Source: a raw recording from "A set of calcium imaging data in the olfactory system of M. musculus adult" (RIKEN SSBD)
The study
In vivo two-photon GCaMP imaging of sensory neurons, their axon terminals in olfactory bulb glomeruli, and mitral/tufted (M/T) cells. The collection compares activity during nasal airflow (natural breathing, artificial sniffing or continuous flow) and during odors at several dilutions; most recordings are narrow strips scanned at about 28 Hz to follow single sniff cycles.

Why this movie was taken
It is one odor trial, acetophenone 1:100 (inferred from the label), in a living tracheotomized mouse under artificial sniffing, one cycle per 0.6 s (inferred). GCaMP3 reports calcium in M/T cells, inferred to be dendrites in glomeruli. Both panels show the same 477 x 24 µm strip, 0.66 µm per displayed pixel. Top: fluorescence (gray). Bottom: dF/F against the mean of 48-53 s; black no change, red, yellow, white increasing rises, blue, cyan falls. 268 frames, 0.104 s apart (about six per sniff), each the mean of 3 scans, cover 48.0-75.8 s of an 81 s recording. The odor lasts 12 s; its onset, about 55 s, is inferred from other trials' signals, not recorded. The map is blurred; motion and bleaching are uncorrected.

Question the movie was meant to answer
Does M/T calcium change around the odor exposure, where along the strip, in which direction, and with what timing relative to the odor and the sniff cycle?

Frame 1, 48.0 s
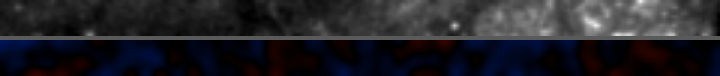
The mitral and tufted cells filmed here are the output neurons of the olfactory bulb. Each typically sends one apical dendrite into a single glomerulus, where its tuft receives glutamate from sensory axons that share one odorant receptor. Periglomerular and other interneurons shape that drive by inhibition, so an odor can raise or lower M/T calcium depending on the glomerulus. GCaMP3 reports this calcium, which enters with dendritic depolarization and spikes, though the sensor smooths rapid firing. Because the pump draws air through the nose every 0.6 s, the trial can ask whether acetophenone shifts average calcium, its sniff-locked rhythm, or both.

At 48.0 s, about 7 s before the inferred odor onset, the cells are in their baseline state under rhythmic airflow. One end of the strip holds two grainy, bright patches, about 90 µm long at the very end and 55-60 µm beside it, parted by a narrow dimmer gap, probably tufts in neighbouring glomeruli; the rest is dimmer. That brightness reflects sensor expression and focus as well as resting calcium, so it does not mark more active cells. The dF/F map shows only weak, scattered rises and falls that do not follow these patches, so no glomerulus-wide response is evident. Noise, slight motion or sniff-linked fluctuation could produce them, and one frame cannot tell these apart.

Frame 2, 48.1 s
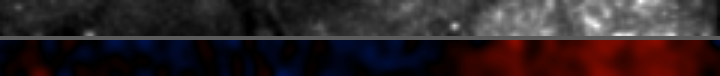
The M/T dendrites in the two bright patches have taken up calcium together, with no odor yet expected. Within about 0.1 s a modest dF/F rise covers both patches, while the rest of the strip stays near baseline or dips slightly. Unlike the scattered fluctuations at 48.0 s, this rise follows the presumed glomerular tissue. The grainy structures stay in place, which argues against a sideways shift, though a small focus change could still contribute.

The likely cause is airflow itself. In other work, many olfactory sensory neurons respond to air pressure as well as odorants, so each inhalation can release glutamate onto M/T tufts and depolarize them. Shared timing would then come from the pump, even if the patches are separate glomeruli; the rise also spans the gap, so map blur or a single larger glomerulus remains possible. One rise does not establish a rhythm: a sniff-locked signal should fall and return about every 0.6 s.

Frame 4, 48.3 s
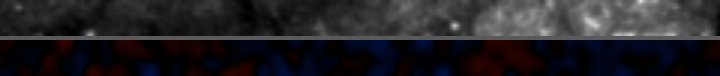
The M/T tufts lose the calcium they gained, but not in step: at 48.2 s the larger patch, at the end of the strip, is already weakening while its neighbour still holds its rise, and by 48.3 s both have largely collapsed. The end patch drops to slightly below its reference, while its neighbour keeps a faint rise. A dip below zero need not mean inhibition, because the reference averages whole sniff cycles and the troughs should fall under it.

Probably sensory drive wanes after an inhalation, spiking slows, and pumps and buffers clear dendritic calcium; local interneurons may help cut the drive short. The unequal fall favours two glomeruli over one, but weakly, since the leftover signal is near the flicker elsewhere. A rise and fall within about 0.3 s fits inside one sniff, yet it is quick for GCaMP3, so focus shifts from heartbeat or breathing remain possible. Recurrence every 0.6 s is still the test.

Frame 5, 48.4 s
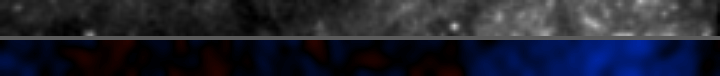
The M/T tufts reach a low point in calcium, probably the trough between inhalations. Both patches and the gap between them now sit clearly below the reference, deepest in the end patch, while the rest of the strip shows only weak mixed flicker. This dip stands well above that flicker, so the drop at 48.3 s was the start of a real decline in fluorescence. The neighbouring patch swings from a faint rise to a dip in one frame, following the end patch by about 0.1 s at most; slightly different glomerular timing could explain that, but so could noise.

Probably sensory terminals release little glutamate in this phase, so spiking falls and calcium clears; interneurons may deepen the pause. The tufts keep their positions as they dim, but GCaMP3 usually decays more slowly, so a focus shift could still contribute. If the pump sets this rhythm, calcium should climb again by about 48.7 s.

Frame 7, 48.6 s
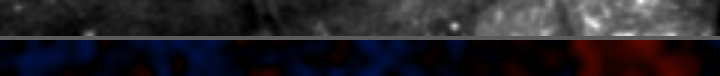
The M/T tufts begin a second calcium rise, about when the pump's 0.6 s cycle predicted. Both patches stay low at 48.5 s, slightly deeper than at 48.4 s, so the trough ran longer than I suggested. Then, within one frame, the end patch climbs above its reference while its neighbour recovers only to about zero. The rest of the strip keeps weak, mostly negative flicker.

Probably a new inhalation has driven sensory terminals to release glutamate, and depolarized tufts admit calcium quickly. The end patch also fell first at 48.3 s, so it may lead its neighbour, or simply swing more. The rise now stops near the dim gap, which strengthens the case for two glomeruli with different timing or airflow sensitivity. One repeat supports sniff-locking but does not prove it. The grain stays in place, yet so abrupt a reversal still leaves room for a rhythmic focus shift.

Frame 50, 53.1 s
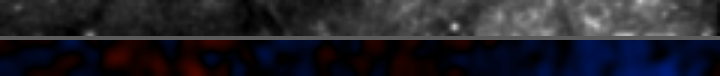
The M/T tufts are still in their airflow-driven baseline rhythm about 2 s before the inferred odor onset, with no lasting shift in calcium. Over the latest sniff, both bright patches sink together to a trough near 52.7 s. The end patch recovers first and crosses clearly above its reference at 52.9 s, its neighbour reaches a weak rise by 53.0 s, and both are below reference again at 53.1 s. The rise recurs about 4.3 s after the one at 48.6 s, close to seven pump cycles, which strengthens sniff-locking. The repeated slight lead favours two glomeruli that differ in airflow sensitivity or inhibition.

The tufts keep the same fine pattern at peaks and troughs, and a small bright spot beside them holds steady while they swing by about 10% either way, so calcium explains the rhythm better than a focus shift. The far end follows the pump too, but only by about 3%, and the dim middle tissue swings weakly in the opposite phase, perhaps through inhibition; in other work, some M/T cells are suppressed by inhalation of clean air alone [PMC6597857]. Dim tissue just inside the far end holds a rise of a few percent from 52.8 s, near the noise, so it could be brief spontaneous activity or fluctuation.

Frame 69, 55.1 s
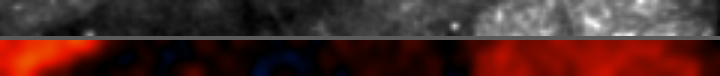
M/T dendrites in at least one glomerulus begin a strong calcium rise, the first plausible acetophenone response. Within one frame, a 40-70 µm area of dim tissue at the far end, which had followed the pump only weakly, jumps to about 35% above its reference and brightens in the raw signal. Its sharp oblique edge, with little change beyond it, suggests a glomerular border. Probably odorant-bound receptors drive sensory terminals to release glutamate there; low resting brightness did not predict weak responsiveness.

Both bright patches also rise together to nearly 20%, beyond their last airflow peak at 54.7-54.8 s. They were deepest near 54.5 s, so another trough was due about now. Odor may add drive with a longer delay than airflow, since olfactory transduction takes time. A focus shift fits the far end poorly, because the jump is about ten times its pre-odor swing and the middle tissue stays near reference.

The faint rise just inside the far end at 53.1 s had vanished by the next two frames, so it was probably a brief fluctuation. Persistence must confirm this onset.

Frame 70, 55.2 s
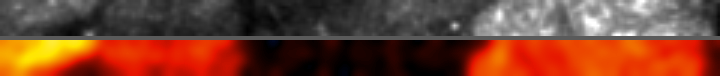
Acetophenone drive now appears to reach M/T dendrites in another part of the strip, so the response spreads across glomeruli with different latencies. The far-end tissue climbs further, as persistence of the onset required. Just beyond its oblique edge, tissue that was flat at 55.1 s jumps well above its reference along about 100 µm and brightens in the raw signal. A less responsive wedge still partly separates the two, supporting a glomerular border there; the new area could be one large glomerulus or two. Its sensory neurons probably bind the odor less strongly or later in the inhalation, or early inhibition delays its M/T cells by roughly one frame.

Both originally bright patches also rise further, well beyond their airflow peaks, so odor probably adds to their sniff-driven input. The roughly 145 µm between these responding zones stays near its reference. That argues against a field-wide brightness change and suggests selective input, though one sniff cannot show how long the rise will last.

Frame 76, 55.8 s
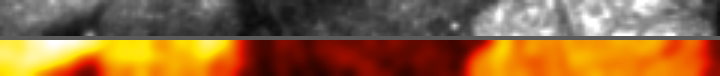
Acetophenone now holds M/T calcium high for a whole sniff, as a sustained response should. The far-end tissue climbs to about 114% above reference by 55.5 s, dips at 55.6 s and reaches about 119% by 55.8 s, so inhalation pulses already ride on its strong odor drive. The zone beyond the oblique edge climbs steeply to about 86% at 55.5-55.6 s, then eases to below 70% as the far end recovers. Its start was only a frame later, but its first peak is lower and its next swing runs opposite. The wedge between them stays low, supporting a border.

The bright patches peak near 55.4-55.5 s, dip at 55.6 s and recover by 55.8 s without nearing their reference, in step with the far end. That timing roughly fits the pump, so odor probably raises their mean calcium while sniff-locked input continues; GCaMP3's slow decay would also fill in the troughs.

The tissue between the zones, flat until 55.4 s, rises weakly to a peak at 55.6 s and then partly falls. It peaks as the patches dip, arguing against light spilling from them. It had a fainter opposed rhythm before odor, so delayed weak drive or inhibition timed by the sniff could explain it.

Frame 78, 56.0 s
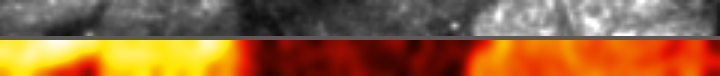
Acetophenone-driven M/T populations now diverge: calcium climbs again in the zone beyond the oblique edge while it eases in both originally bright patches. Most of that zone strengthens at 55.9 s and again at 56.0 s, about half a second after its first peak. A second inhalation has probably delivered more odor to its sensory neurons, adding calcium before the first load cleared. The far-end tissue stays very high, just past its second peak and beginning to ease with the patches; near-saturating input or sensor may make its swing look small beside its mean.

The bright patches weaken over the same two frames, though they remain well above their reference. Their pre-odor rhythm put the next peak near 55.9-56.0 s, so this sniff peaks about a frame early, still consistent with the pump. Odor-recruited interneurons might cut the drive slightly short, or stronger input might simply bring the peak forward. The opposite changes argue against a field-wide brightness artifact. Because the zone had almost no rhythm before odor, a rhythmic focus shift alone is unlikely to create its opposed phase; a longer delay in sensory drive or inhibition is more plausible. Tissue between the zones only flickers weakly here.

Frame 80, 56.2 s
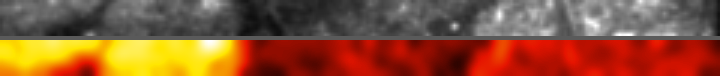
Sniff-linked calcium swings now differ across the strip while acetophenone drive persists. M/T tufts in both originally bright patches lose much of their odor-evoked calcium at 56.1 s and slightly more at 56.2 s, yet stay above reference. Their pre-odor rhythm predicts a trough near 56.3 s, so this fall fits the pump within about a frame. Probably sensory glutamate release wanes between inhalations, perhaps helped by interneuron inhibition.

The far-end tissue falls with them, from about 114% above reference at 56.0 s to 86% at 56.2 s, a drop as large as theirs but from a much higher level. Its calcium therefore follows each sniff, and its strong drive keeps it high through the pause. The zone beyond the oblique edge does the opposite: it peaks at about 90% at 56.1 s and is still high at 56.2 s, strongest in one corner. Later-arriving sensory input, or inhibition that lifts late in the cycle, could shift it by nearly half a sniff.

Tissue between the responding zones rises again at 56.1 s and stays raised, about one cycle after its 55.6 s peak. It again opposes the patches as it faintly did before odor, now with a larger swing, so a weak odor effect on that rhythm looks likely.

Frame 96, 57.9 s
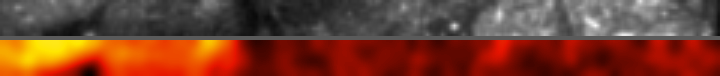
Acetophenone still drives the M/T dendrites, but unequally: the far-end glomerulus holds most of its calcium response while the zone beyond the oblique edge loses much of its own. At matched pump phase, 56.2 s against 57.4 s, that zone drops from about 84% to about 50% and keeps a stronger corner, and both originally bright patches sink much closer to reference, while the far end falls only from 86% to about 69%. Receptor adaptation or inhibition of sensory terminals or M/T cells probably trims the drive. Falling odor would also fit, if near-saturated receptors sustain the far end. Uniform bleaching would not spare it.

The far end keeps its sniff rhythm, with a low at 57.4-57.5 s and a peak near 100% at 57.7 s; its swing is as large as in the first odor sniffs. The bright patches rise with it, from 57.4 to 57.6-57.7 s, while the zone beyond the edge and the weak middle tissue reach their lows. This opposition has repeated for several sniffs, suggesting glomerulus-specific phases of input or inhibition. The zone barely followed the pump before odor, so focus shift alone is an unlikely cause.

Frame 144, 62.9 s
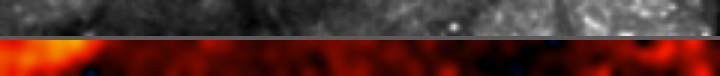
Sustained acetophenone drive has narrowed to mainly the far-end glomerulus. Its M/T dendrites still reach calcium peaks of about 78% above reference at 62.5 s, down from about 100% at 57.7 s, while the zone beyond the oblique edge has fallen to a faint remnant of 10-15%, even in its stronger corner. The odor should still be on, and the far end's strong peaks suggest that it is still arriving. Receptor adaptation or growing inhibition therefore probably silenced the neighbouring zone; in other work, prolonged odor weakens glomerular responses mainly by adapting the sensory neurons [PMC4585128]. A falling concentration could do the same if far-end receptors are more sensitive. The oblique edge now separates active from nearly quiet tissue, strengthening the case for a border.

The originally bright patches part ways. The smaller one swings around its reference again, much as airflow alone drove it, while the end patch keeps a modest rise, barely touching reference in its trough at 62.8 s. Both peak near 62.4-62.5 s. The unequal decline strengthens the case for two glomeruli. The far end swings with them, slightly later by less than 0.1 s. Middle tissue stays weakly raised and still opposes them.

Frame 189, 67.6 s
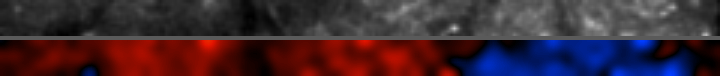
The far-end glomerulus abruptly loses its calcium response about 12 s after odor onset, when the exposure should end. Its M/T dendrites still peak at about 70% above reference at 66.6 s and hold 46% at 66.9 s, then fall steadily to under 10% by 67.5-67.6 s. Both originally bright patches keep their airflow rhythm, peaking at 67.2-67.3 s and dipping below reference at 67.6 s, so the far end misses a rise while air still flows. Probably odorant has left its receptors and glutamate release has stopped, or inhibition has cut the drive; one missed sniff cannot show whether the loss will last. Clearance within about 0.6 s means GCaMP3 decay alone could not have sustained the long response.

The smaller bright patch has slipped slightly below reference on average since about 64 s, while the end patch stays raised. Odor-driven inhibition could do this, though slow drift could contribute.

As the far end falls, the zone beyond the oblique edge regains modest calcium, from about 4% to 23%, peaking near 67.4-67.5 s within distinct borders before easing. Its opposed sniff swings had lately topped out near 12%, so the rise is larger than that rhythm. Release from odor-driven inhibition could cause this off-response, supporting inhibition in its earlier decline.

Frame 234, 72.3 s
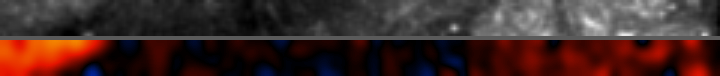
The far-end glomerulus has resumed strong, sniff-paced activity, so its loss of calcium at the expected odor offset was a pause of about one sniff. Its M/T calcium rises again from 67.8 s, returns to 64-67% above reference at 68.5-69.1 s, nearly its last peak before the pause, then slowly declines to peaks near 50%, lowest at 71.8 s and highest at 72.1-72.2 s. Before odor its rhythm was several times weaker, so airflow alone is probably not enough; lingering odorant, or after-discharge in sensory neurons boosted by airflow, could drive it. Brief inhibition at offset might explain the pause. The bright patches kept their rhythm through it, so a general loss of airflow is unlikely, and the same pause follows onset by about 12.5 s in three repeat trials, which ties it to the odor timing.

The original patches still follow the pump, dipping at 71.8 s, peaking strongly at 72.1 s and falling by 72.3 s, slightly ahead of the far end. The smaller one now averages about 10% above reference and swings more than before odor, as if released from suppression, though slow drift could add to this.

The zone beyond the edge stays raised until about 68.1 s, then returns to near reference and no longer opposes the patches, which favours a transient off-response. The middle tissue also loses its odor-period rise, keeping only its faint opposed rhythm.

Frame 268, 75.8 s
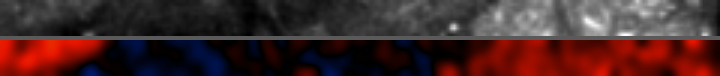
The far-end glomerulus's after-response is weakening but remains sniff-paced. Its M/T dendrites, which swung between about 24% and 52% above reference around 72 s, now sink to about 12% at 75.5 s, then refill within the same oblique edge to only about 32% at 75.7 s. Probably lingering odorant or sensory after-discharge now sustains little drive between inhalations, while each airflow pulse still triggers glutamate release. Both original patches remain strongly rhythmic, so general bleaching is an unlikely cause of the decline. They reach their trough at 75.4-75.5 s, slightly before the far end, and fall sooner after the shared peak; the average lag is below 0.1 s, and different receptor drive or inhibition could set it.

The zone beyond the edge stays a few percent below reference from 75.3 s, through the patches' trough and peak, perhaps from lingering inhibition or slow drift. It lacks an opposed rise, supporting a transient off-response at 67.4-67.5 s. Middle tissue still rises by 1-2% during the patches' trough, the same faint opposed rhythm it had before odor, so that rhythm does not need odorant; airflow-timed inhibition or a small optical effect could produce it.

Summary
M/T dendrites in this olfactory bulb strip receive glutamate from sensory axons, glomerulus by glomerulus, while local interneurons shape that drive. Before odor, the two bright tufts followed the pump by about 10% either way, probably through airflow-sensitive sensory neurons; the far end followed by only about 3%, and the middle tissue swung faintly in the opposite phase. From 55.1 s, probably driven by acetophenone, calcium rose in the far-end glomerulus and both tufts, then at 55.2 s in the zone beyond the oblique edge; tissue between rose weakly. The far end kept a strong sniff rhythm on top of its response throughout, while the zone swung nearly half a sniff later. By 57.9 s the zone and tufts had lost much of their response, and by 62.9 s the zone was nearly quiet and the smaller tuft swung around its reference, though the end tuft stayed modestly raised. The far end fell near reference around 67.6 s, about 12.5 s after onset, resumed at 67.8 s, and declined slowly to 75.8 s. Adaptation and inhibition probably sculpted these differences.

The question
The movie answers most of it. Calcium clearly changes, mostly upward: compare 48.0 and 55.8 s. The far end (peaks near 120%) and oblique-edge zone (near 90%) respond most, the originally bright tufts reach about 60%, and the middle rises by less than 20%; 57.9 s shows their unequal decline. Onset spans about one frame across glomeruli. Sniff-locking exists before odor and persists through it: the far end and tufts share nearly one phase, the zone and middle nearly the opposite. Steady fine structure in the tufts and a steady bright spot make focus shift an unlikely main cause. The smaller tuft dips slightly below reference on average late in the odor and rises afterwards, which hints at suppression but does not prove it, since slow drift remains. Exact odor latency remains unresolved because valve and pump times are not recorded.

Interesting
1. The far end pauses for about one sniff at the expected offset, then resumes as a slowly fading after-response. The same pause falls 12.5-12.6 s after onset in three repeat trials, while the tufts' airflow rhythm continues. Offset inhibition followed by lingering odorant or sensory after-discharge could explain this. The pattern is clear, the cause uncertain. Log valve, flow and odor concentration, and image sensory terminals.

2. The oblique-edge zone goes quiet while the far end stays active, then rises briefly to about 23% at 67.4-67.5 s. Adaptation or inhibition could quiet it; release from inhibition could cause the rise. The decline is clear; repeat trials also show a rise near offset, but its size varies. Vary concentration and block GABA receptors locally.

3. During odor the zone swings about 0.28 s, nearly half a sniff, behind the end tuft, although it barely followed the pump before; the repeat trials agree. Later-arriving odor drive, or inhibition early in each sniff, could set this phase. The timing is clear, the cause is not. The far end's lag of 0.03-0.08 s is smaller than one frame. Analyze the original 28 Hz scans against pump pressure while imaging sensory input.

